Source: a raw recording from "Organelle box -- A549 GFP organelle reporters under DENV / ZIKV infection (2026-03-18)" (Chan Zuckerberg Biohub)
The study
Live A549 human lung adenocarcinoma cells, each well carrying one GFP-tagged organelle marker, were imaged in 3D every 6 h on a spinning-disk confocal, in two uninfected wells, one Dengue-virus well and one Zika-virus well per marker. The collection allows organelle appearance to be compared between conditions.

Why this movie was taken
It is one uninfected control field (well B4) among many, not chosen for what it shows, and may be uneventful. Left panel: GFP-tagged ATG101, a marker for autophagosome formation sites, as a maximum projection that may not span the cells' whole depth; gamma 0.7, fixed contrast, brightest parts can saturate. Right panel: label-free phase of the same field, one plane, reconstructed from brightfield. No nuclear or membrane channel is shown, and none reports infection. Scale 0.353 µm per pixel. Only 4 frames, at 0, 6, 12 and 18 h after the first; cells can move, divide or detach unseen between them. No correction for bleaching, drift or focus was added. Fields of one well may overlap and are not independent replicates.

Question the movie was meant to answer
How do the ATG101 signal and the shape, number and position of uninfected cells compare across 18 h, as a reference for the infected wells?

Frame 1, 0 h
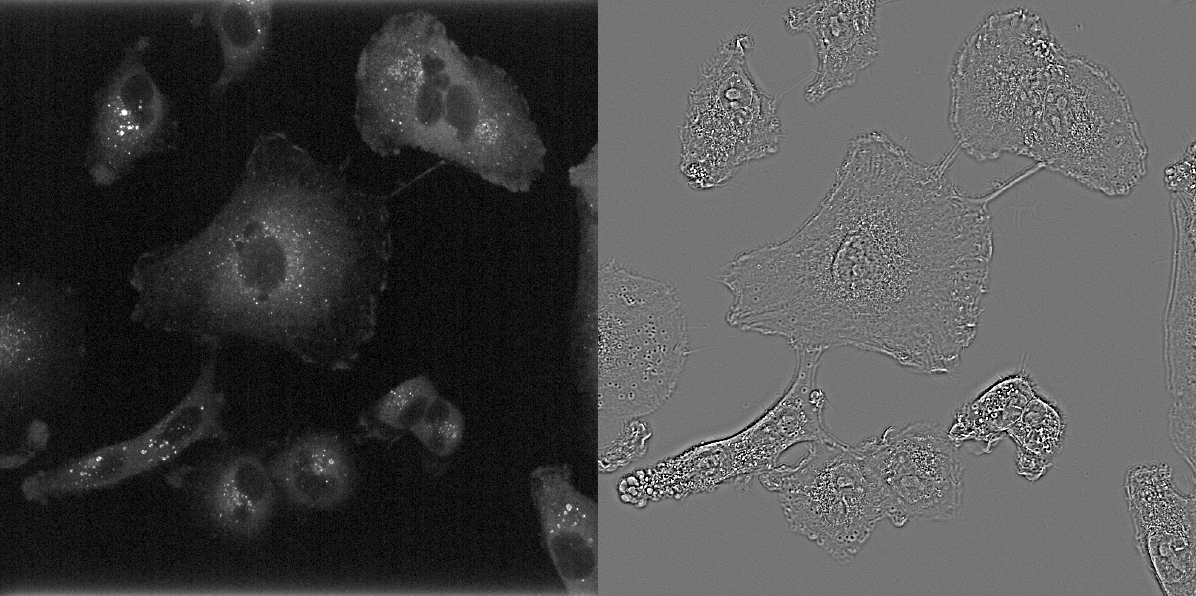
These A549 lung carcinoma cells are spread sparsely and attached, with GFP-tagged ATG101 reporting the machinery that starts autophagosomes. In other work, ATG101 binds and stabilises ATG13 within the ULK1–FIP200 complex. When nutrients are scarce or cargo needs clearing, that complex gathers on ER-associated membrane and recruits lipid kinase and other ATG proteins to build a phagophore, then disperses within minutes. Images 6 h apart therefore sample the balance of autophagy initiation and cannot follow single events. Dengue and Zika are known to remodel ER and engage autophagy, so this uninfected field shows how much cells vary without virus.

Most ATG101 is now a diffuse cytosolic pool that leaves the nuclei darker, with scattered puncta, as expected of basal autophagy. The broad, flat central cell has many fine perinuclear puncta, while several smaller cells carry fewer, larger, brighter ones. Some puncta are probably initiation sites; the largest could instead be tag aggregates or autofluorescent lysosomes, which one marker cannot separate. The upper large cell contains several rounded nuclear-like shadows flanked by two granular clusters, suggesting multinucleation or two closely joined cells. A thin tether links it to the central cell, perhaps a retraction fibre or the remnant of an earlier division.

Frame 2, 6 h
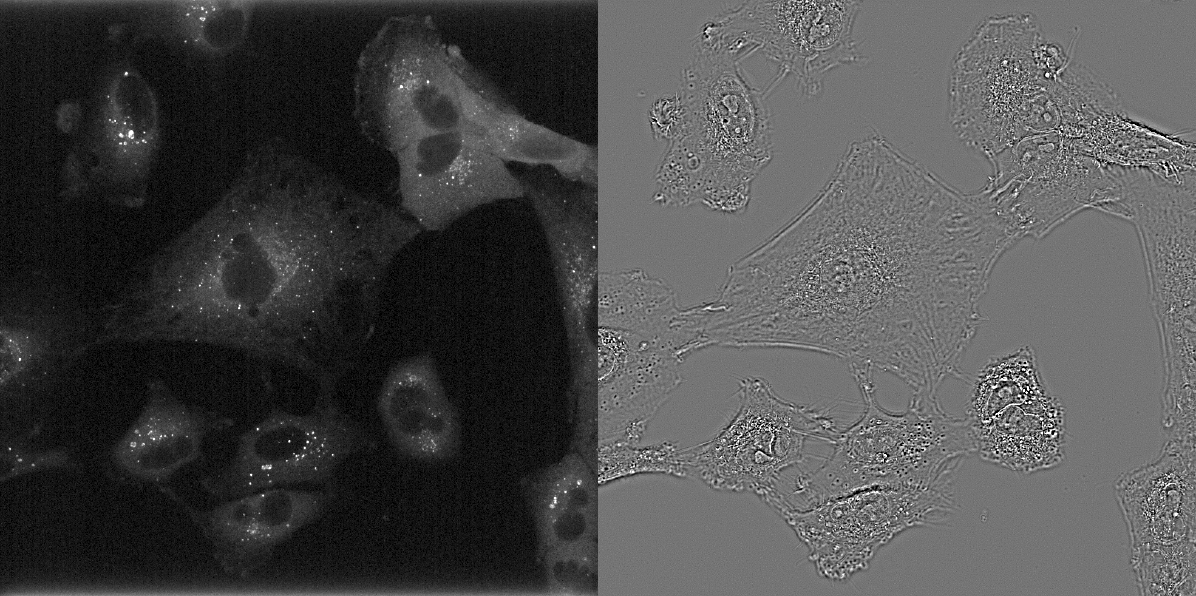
Over these 6 h the cells mainly moved and made contact, while their autophagy pattern stayed basal. The central cell has drawn out corners toward its neighbours and meets the upper group directly where the thin tether ran. Its patchy, ruffle-like right margin has given way to a smooth concave arc, with straight fibres visible in phase. Actomyosin tension between anchored corners probably explains both.

In the upper group, two large nuclear shadows now lie with separate puncta clusters beside an elongated cell with its own nucleus, which favours closely joined cells over one multinucleated cell. The elongated cell may have crawled in from the edge. The small bilobed body has closed its cleft and spread by roughly a third, into one oval outline that keeps a puncta cluster at each end, so it could be binucleate or a tight pair. The lower cells have rearranged too much to trace, and no mitosis is caught.

ATG101 remains largely cytosolic, and puncta per cell area are essentially unchanged. The upper-left cell again has a very bright perinuclear cluster, which could mean lasting aggregates or lysosomes, or repeated initiation there.

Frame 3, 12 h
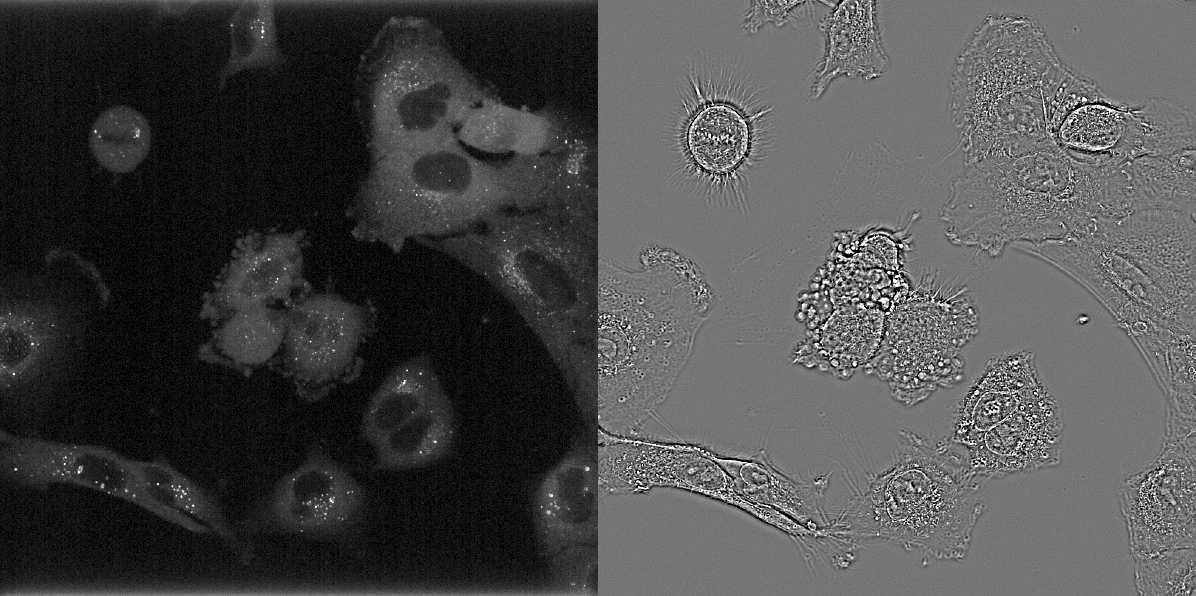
Cell division now reshapes this field. The upper-left cell has rounded up inside a halo of retraction fibres, and phase shows a bar across its middle, probably a metaphase plate. Its ATG101 haze fills most of the cell, as expected once the nuclear envelope breaks down, and its bright cluster has shrunk to about six clear puncta, mostly near the ends of the bar. In other work CDK1 represses autophagy initiation in mitosis (PMC7138195), though another study finds that it promotes it (PMC7282624). One tall cell, perhaps not imaged through its full depth, cannot test this.

The broad central cell is gone, and at least three compact, blebbing bodies sit there. They keep its mostly fine puncta, unlike the coarser ones of the lower cells, so it probably rounded and split several ways, perhaps a multipolar division of a polyploid cell. One lower cell is unaccounted for, and early apoptosis or immigrant cells remain possible. One body lacks a clear nuclear shadow, which would fit recent mitotic exit.

A rounded body with very bright haze lies about where the elongated cell of the upper group was, and it may also be mitotic. The bilobed cell has spread further, but its two nuclei, each with its own puncta cluster on the outer side, leave a binucleate cell and a tight pair equally open. Interphase cells keep scattered puncta, so there is no field-wide induction.

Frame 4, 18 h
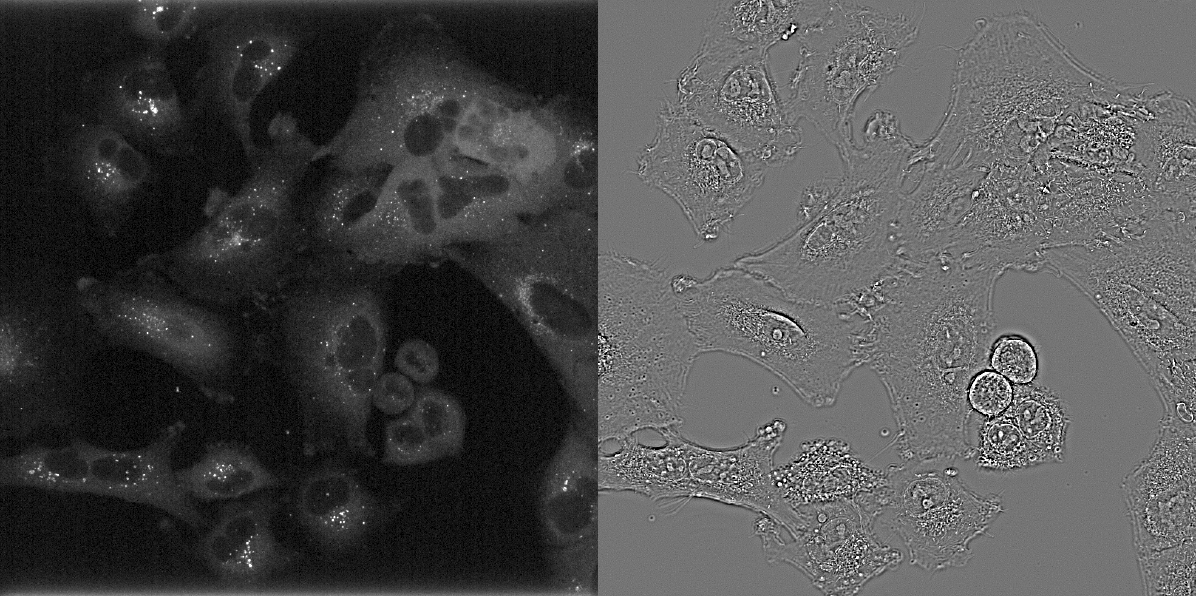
Division continues, and most cells that had divided or rounded have spread, so the field is clearly more crowded. Where the metaphase cell stood, two flattened cells, probably its daughters, each carry bright perinuclear ATG101 puncta, so clustering resumes after mitosis, though inherited aggregates could look the same.

At least four broad, dim, nucleated cells now lie around the blebbing bodies' site, one partly against the upper group. This weakens the apoptosis reading and fits division of the central cell, but not a simple three-way split; a hidden fourth body, a further division or an immigrant could explain the extra cell. Their dim haze probably reflects thinned cytoplasm rather than ATG101 loss.

In the upper group, the lower cell's single nucleus, about 210 µm² in outline, has been replaced by two lobed nuclei flanked by puncta, with no clear border between them. It probably divided unseen with incomplete cytokinesis. The rounded body has become a bright area with many small nuclear shadows, perhaps nuclei fragmented by faulty chromosome segregation.

Where the bilobed cell lay, two flattened nuclei of about half the former outline area now adjoin two small round cells. Narrow dark shadows in the round pair suggest condensed chromosomes of sisters just finishing mitosis. All four could come from two joined cells dividing at slightly different times, or from a multipolar division. The flattened pair has few bright puncta.

ATG101 stays mostly cytosolic, with puncta per cell area unchanged. This control therefore shows large shape and number changes without virus and without field-wide autophagy induction.

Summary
ATG101 helps stabilise the ULK1 complex that starts autophagosomes. Here most of it stays cytosolic, with puncta that may be initiation sites, aggregates or lysosomes. At 0 h the A549 cells are sparse; the large central cell has fine puncta, and several smaller cells have fewer, brighter ones. By 6 h the cells have moved and made contacts, and the central cell spans anchored corners with straight fibres, probably under actomyosin tension.

At 12 h the upper-left cell is rounded, probably in metaphase, with few puncta. At least three blebbing bodies occupy the central cell's place, and a rounded cell lies in the upper group. By 18 h the upper-left cell's probable daughters have spread and carry bright clusters, at least four broad, dim cells lie around the former central cell's site, one large nucleus of the upper group has been replaced by two, and a small round pair is probably finishing mitosis. Attachment, rounding for division and respreading thus reshape the cells while autophagy looks basal throughout.

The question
Partly answered. All four frames show mainly cytosolic ATG101 with puncta that vary from cell to cell. Puncta per cell area stay level (about 14 to 16 per 1000 µm² at one detection threshold), and two other uninfected fields give similar values (about 12 to 16). Cell shape and position change strongly (0 to 6 h and 12 to 18 h). The area with visible ATG101 signal grows by about half, from roughly 14,500 to 22,000 µm², through spreading, probable divisions and perhaps immigration; both other controls also fill in. Infected wells should therefore be judged against this wide baseline: rounding, blebbing and several nuclei in one outline can all appear without virus. Exact counts, lineages and autophagic flux cannot be read, because the interval is 6 h, nuclei and membranes are unlabelled, and thickness, focus and bleaching affect brightness. One field does not represent the well.

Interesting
1. The central cell may have divided into three or more cells (6 to 18 h), as a polyploid cell with extra centrosomes could. Its unusually large nucleus and the fine puncta shared with the blebbing bodies support this. Confidence is low to moderate, because at least four broad cells follow, one lower cell is unaccounted for, and immigrants could mimic it. Imaging every 5 min with labelled DNA and centrosomes would test it.

2. Puncta patterns may follow lineage. The upper-left cell's bright cluster shrinks at metaphase and bright clusters reappear in its probable daughters, while the blebbing bodies keep the central cell's mostly fine puncta; one of the broad cells that follow has a bright cluster, so the pattern is not strict. Inherited aggregates or lysosomes, or a heritable autophagy set point, could explain this. Confidence is low. Tracked lineages with FIP200, WIPI2 and LAMP1 markers, plus ULK1 or VPS34 inhibition, would separate these.

3. Division in the upper group may be faulty (12 to 18 h). The rounded cell is followed by a bright area with many small nuclear shadows, suggesting faulty segregation or mitotic slippage, and its neighbour's single nucleus is followed by two lobed nuclei without a clear border, suggesting incomplete cytokinesis. Confidence is low to moderate, since overlapping cells could look similar. DNA, lamin and membrane labels with frequent imaging would tell.

